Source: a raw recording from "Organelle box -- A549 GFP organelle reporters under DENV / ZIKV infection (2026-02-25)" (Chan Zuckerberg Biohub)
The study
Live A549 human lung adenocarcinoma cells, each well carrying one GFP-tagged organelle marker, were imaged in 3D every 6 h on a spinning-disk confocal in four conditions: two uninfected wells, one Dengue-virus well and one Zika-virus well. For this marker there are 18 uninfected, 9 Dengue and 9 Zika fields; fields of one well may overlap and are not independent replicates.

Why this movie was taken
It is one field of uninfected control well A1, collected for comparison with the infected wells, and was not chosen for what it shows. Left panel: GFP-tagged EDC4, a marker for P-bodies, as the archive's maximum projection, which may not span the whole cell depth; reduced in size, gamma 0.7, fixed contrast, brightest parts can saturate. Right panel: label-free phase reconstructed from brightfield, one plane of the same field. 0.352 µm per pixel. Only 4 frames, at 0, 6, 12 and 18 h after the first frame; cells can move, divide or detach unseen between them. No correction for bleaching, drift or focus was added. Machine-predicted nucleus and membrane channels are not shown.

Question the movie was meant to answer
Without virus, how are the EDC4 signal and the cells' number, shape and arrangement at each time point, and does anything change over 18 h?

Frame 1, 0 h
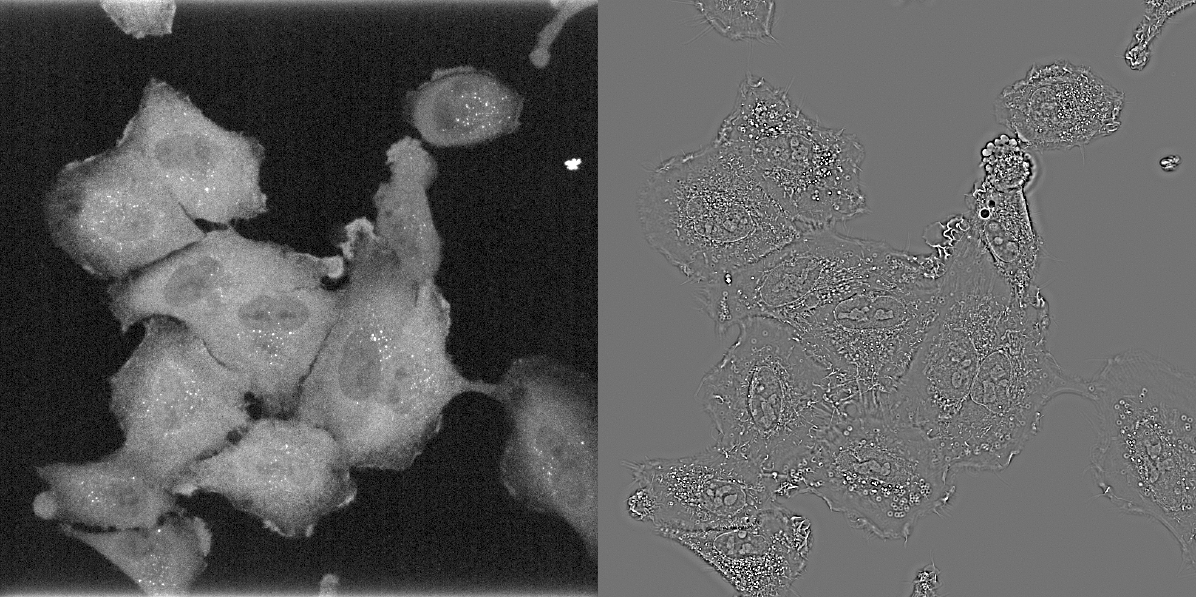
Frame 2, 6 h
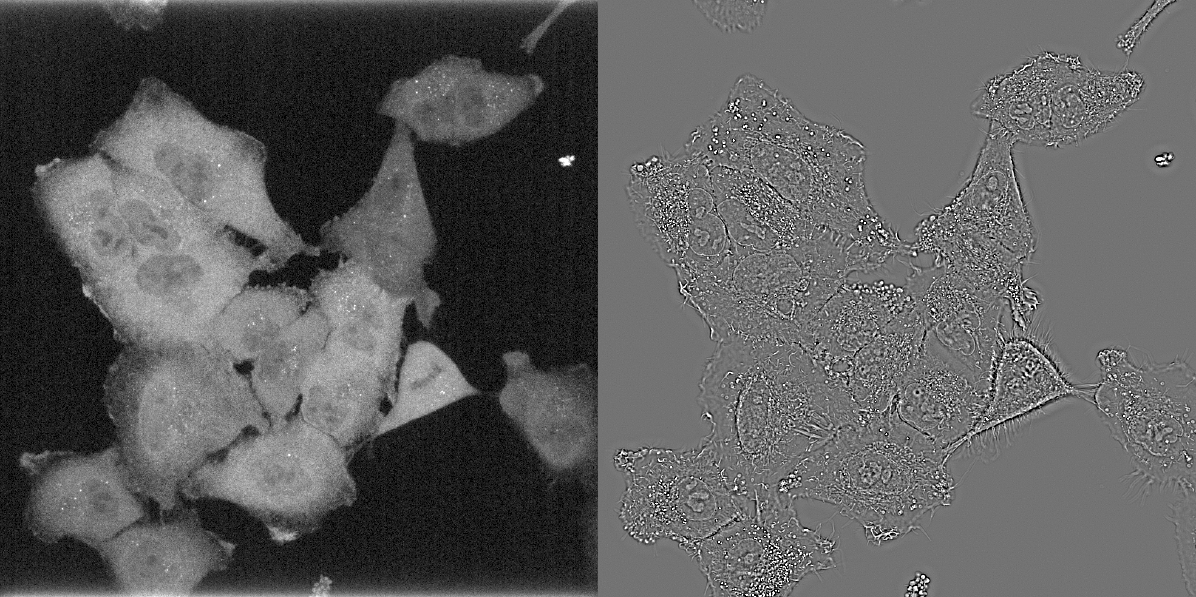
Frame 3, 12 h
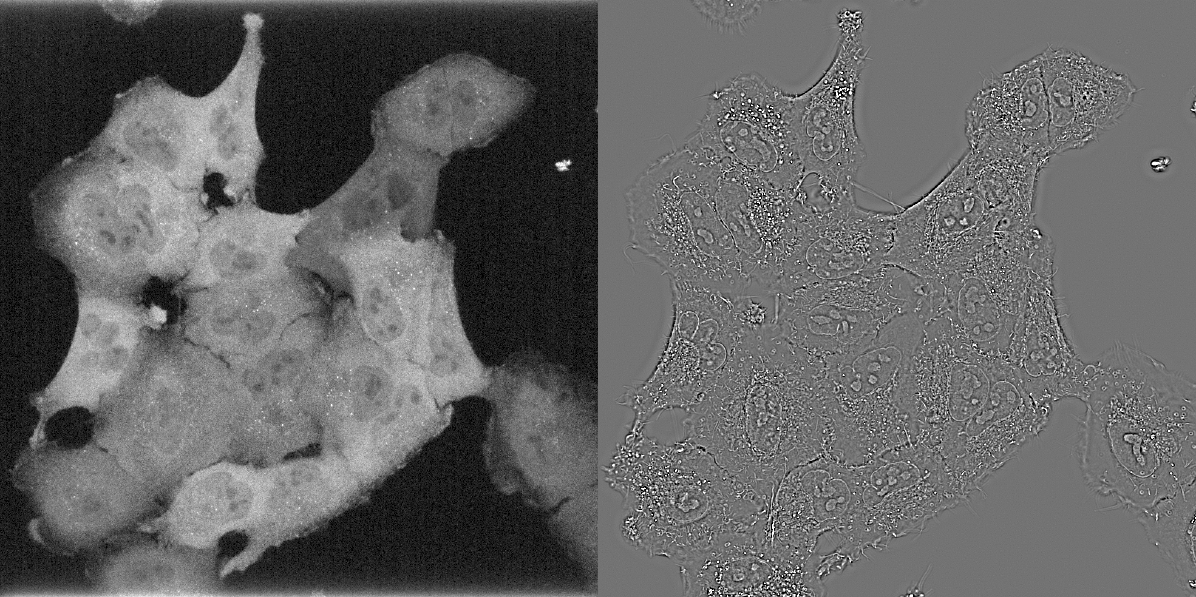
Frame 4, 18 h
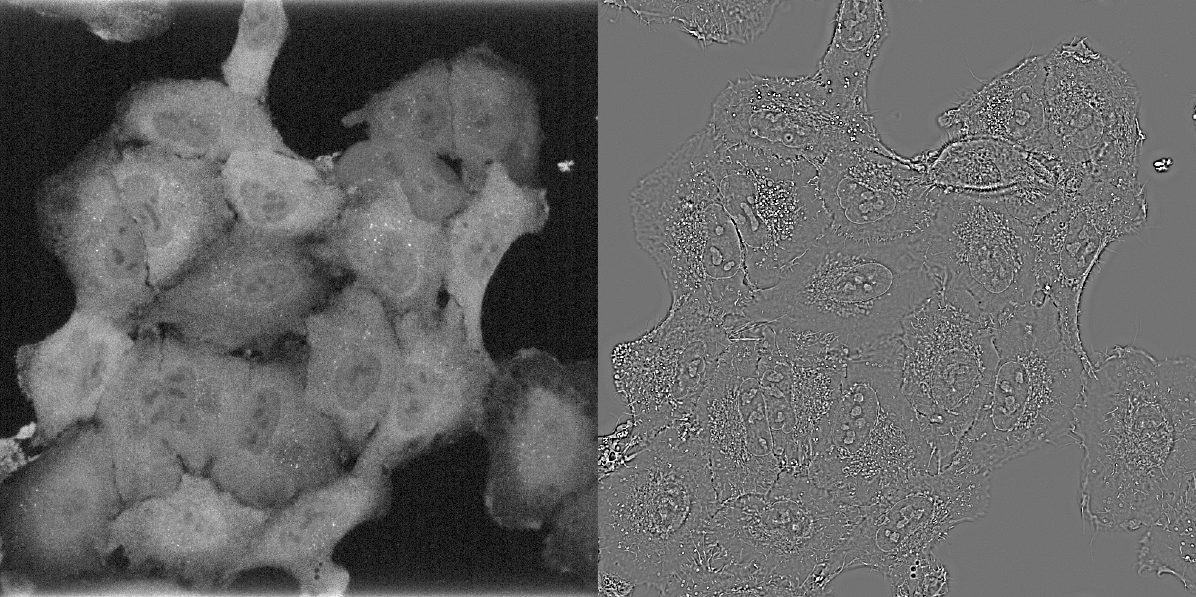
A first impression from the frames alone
Cells richest in EDC4 puncta at 0 h seem to be the ones replaced by nuclear pairs at 6 h. At 0 h the brightest EDC4 clusters sit beside nuclei in the upper-right, right, central and upper-left cells. By 6 h close nuclear pairs or small paired cells lie near each of these places, with fewer bright puncta. The flatter lower-left cell had weaker puncta and kept one nucleus until 12 h. In other human cells P-bodies multiply through S phase and dissolve before division (PMC3534667). A guess follows: high puncta load marked cells late in the cycle, and a partly synchronous round of division caused much of the early fall. This would make part of the baseline decline cell-cycle driven rather than stress or imaging driven. Links between cells across the 6 h gap are uncertain, and the lower-left cell later appears to divide without an obvious rise in puncta, which argues against a strict rule.

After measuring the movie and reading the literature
P-body-rich cells and later division: a modest link
In this field 4 of the 5 lung cancer cells with the most P-body dots had divided or entered division six hours later, but 20 of 28 non-dividing cells across four fields also lost dots, so division is not needed for the early fall.

P-bodies are droplets of RNA-decay proteins such as EDC4. In U2OS cells they are more numerous in S/G2 than in G1 and dissolve in mitosis (PMC3534667, a check, FUCCI with an EDC4 antibody). The first reader proposed that puncta-rich cells here were late in the cycle and that their division caused much of the early drop. No cell-cycle reporter was filmed, so phase could not be tested; what follows uses outcome only.

The link to division is present but modest. In this field 4 of the 5 puncta-richest of 12 scored cells had divided or entered mitosis by 6 h (24, 18, 14 and 13 puncta); a fifth divider had 3, and non-dividers 2 to 15. Compared within fields, over three fields, AUC is 0.75, p 0.03; without the main field it is 0.72, p 0.15. My first pooled test looked weaker (0.57-0.60 elsewhere) because one field had no scored dividers. The split of the right 'cell', which already had two nuclei, is arbitrary.

There are clear counterexamples. The lower-left cell, called puncta-poor, was third richest, fell from 15 to 3 without dividing by 6 h, and shows a nuclear pair only at 18 h. In uninfected1_0 two dividers had 2 and 1 puncta; in uninfected2_0 a non-divider fell from 21 to 2. From 6 to 12 h in the main field the apparent dividers had 3, 1 and 9 puncta, no different from the rest.

Division is not required for the fall. Among non-dividers of four uninfected fields, 20 of 28 lost puncta, 3 were unchanged and 5 rose: 170 to 85, -50%. Dividers with progeny went 160 to 105, -34%, 7 of 11 falling. This was the reader's own refutation test. It is not uniform: without uninfected2_8 it loses significance at strict thresholds, and in the main field dividers lost more than non-dividers (-60% against -46%), so division may add there.

Density was lower at 6 h in all six movies opened, virus wells included, though total counts in uninfected1_0 barely changed (62 to 60) and density rose late in one Zika field. Signal, noise, puncta sharpness and recovery of injected puncta were steady; a maximum projection over a shifted Z range remains possible.

Synchrony is neither needed nor excluded: 4 or 5 of 12 cells against 2.5 expected (P 0.23 and 0.08; cycle length assumed).

Best reading: a known, loose cell-cycle relation, with a fall in puncta that also affects non-dividing cells and whose cause is untested. The record has no paper and I found none. FUCCI with frequent imaging would settle it.

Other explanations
(a) Chance or selection of the field that suggested the idea. For: other fields alone p 0.15; pooled p 0.07-0.11. Against: within-field p 0.03 and published FUCCI data. About 25%.

(b) Size or thickness: larger cells contain more detected puncta. For: nuclear size and volume not controlled. Against: small K (4,465 px area) had 18; dividing by cell signal gives AUC 0.83. About 30% as contributor; compatible with the cell cycle.

(c) Stable differences between cells in expression or clone. For: EDC4-dim cell f in uninfected1_0 had 36 and its daughters 19 and 11; a dim cell in uninfected2_8 went 24 to 21 without dividing. About 50% as contributor.

(d) Bleaching, defocus or detection loss. Against: steady signal and noise, recovery of injected puncta, unchanged sharpness. A projection covering a different Z range remains open. About 10%.

(e) Wrong links over 6 h. Weakest in the central/right cluster: three nuclei became four interphase nuclei plus one mitotic cell. Without that cluster's dividers AUC stays 0.93 but p is 0.11.

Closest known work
PMC3534667 (opened at keyword passages; Aizer 2013) is nearest. Same: human cells; FUCCI with anti-Hedls, an EDC4 antibody; PBs 4±2 in G1 and G1/S, 7±3 in S/G2, undetectable in mitosis, fewer in daughters than mother, no correlation of number before and after mitosis. Differs: U2OS, live reporter Dcp1a; the passages read do not describe prediction of division or an hours-long baseline decline. Left as new: only the A549 cell line and the observation that non-dividers lose puncta too, in one dataset.

PMC4356155 (opened at passages): GW bodies absent in G1, larger and more numerous in late S/G2. Differs: HEp-2, GW182, review statement.

PMC6828937 (opened at passages): PB number, marker intensity and area oscillate in low-serum-arrested Neuro2A cells, so number can change without division. Differs: mouse, dexamethasone-synchronised, fixed cells.

PMC13615683 (not opened, search result only): DYRK1B phosphoproteomics naming P-body components.

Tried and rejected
Bleaching, focus and detection loss: not supported. Gamma, scaling and reduction in size were common to all frames, so they cannot alone produce a change in time, but faint puncta may be lost; saturated pixels occur within cells (72 and 17 in the main field), affecting brightness more than count. A maximum projection of a changed Z range could lower counts and cannot be tested here.

The pooled AUC of a check was too pessimistic, because it mixed in uninfected2_8, which has non-dividers but no scored divider; checks compare within fields. A weak-peak count (nabs) mainly counted noise and was dropped; edge bands were excluded.

The rounded pair in uninfected2_8 had 0 puncta each at z>5, but only 528 and 973 px were measurable, so this is weak support for loss in mitosis.

Against a steady fall: total counts in uninfected1_0 barely changed (62 to 60), with new cells entering and some regions unmatched; counts later rose in uninfected1_0 (32 to 46), uninfected2_8 (55 to 65) and Zika (density 43.6 to 116.8 at 18 h). Density falls partly because cell area grows.

Outcomes were scored by one unblinded viewer; unsure links were left out; some outlines merge neighbours (region c of uninfected2_8). Cells in a field are not independent, so p values are descriptive.

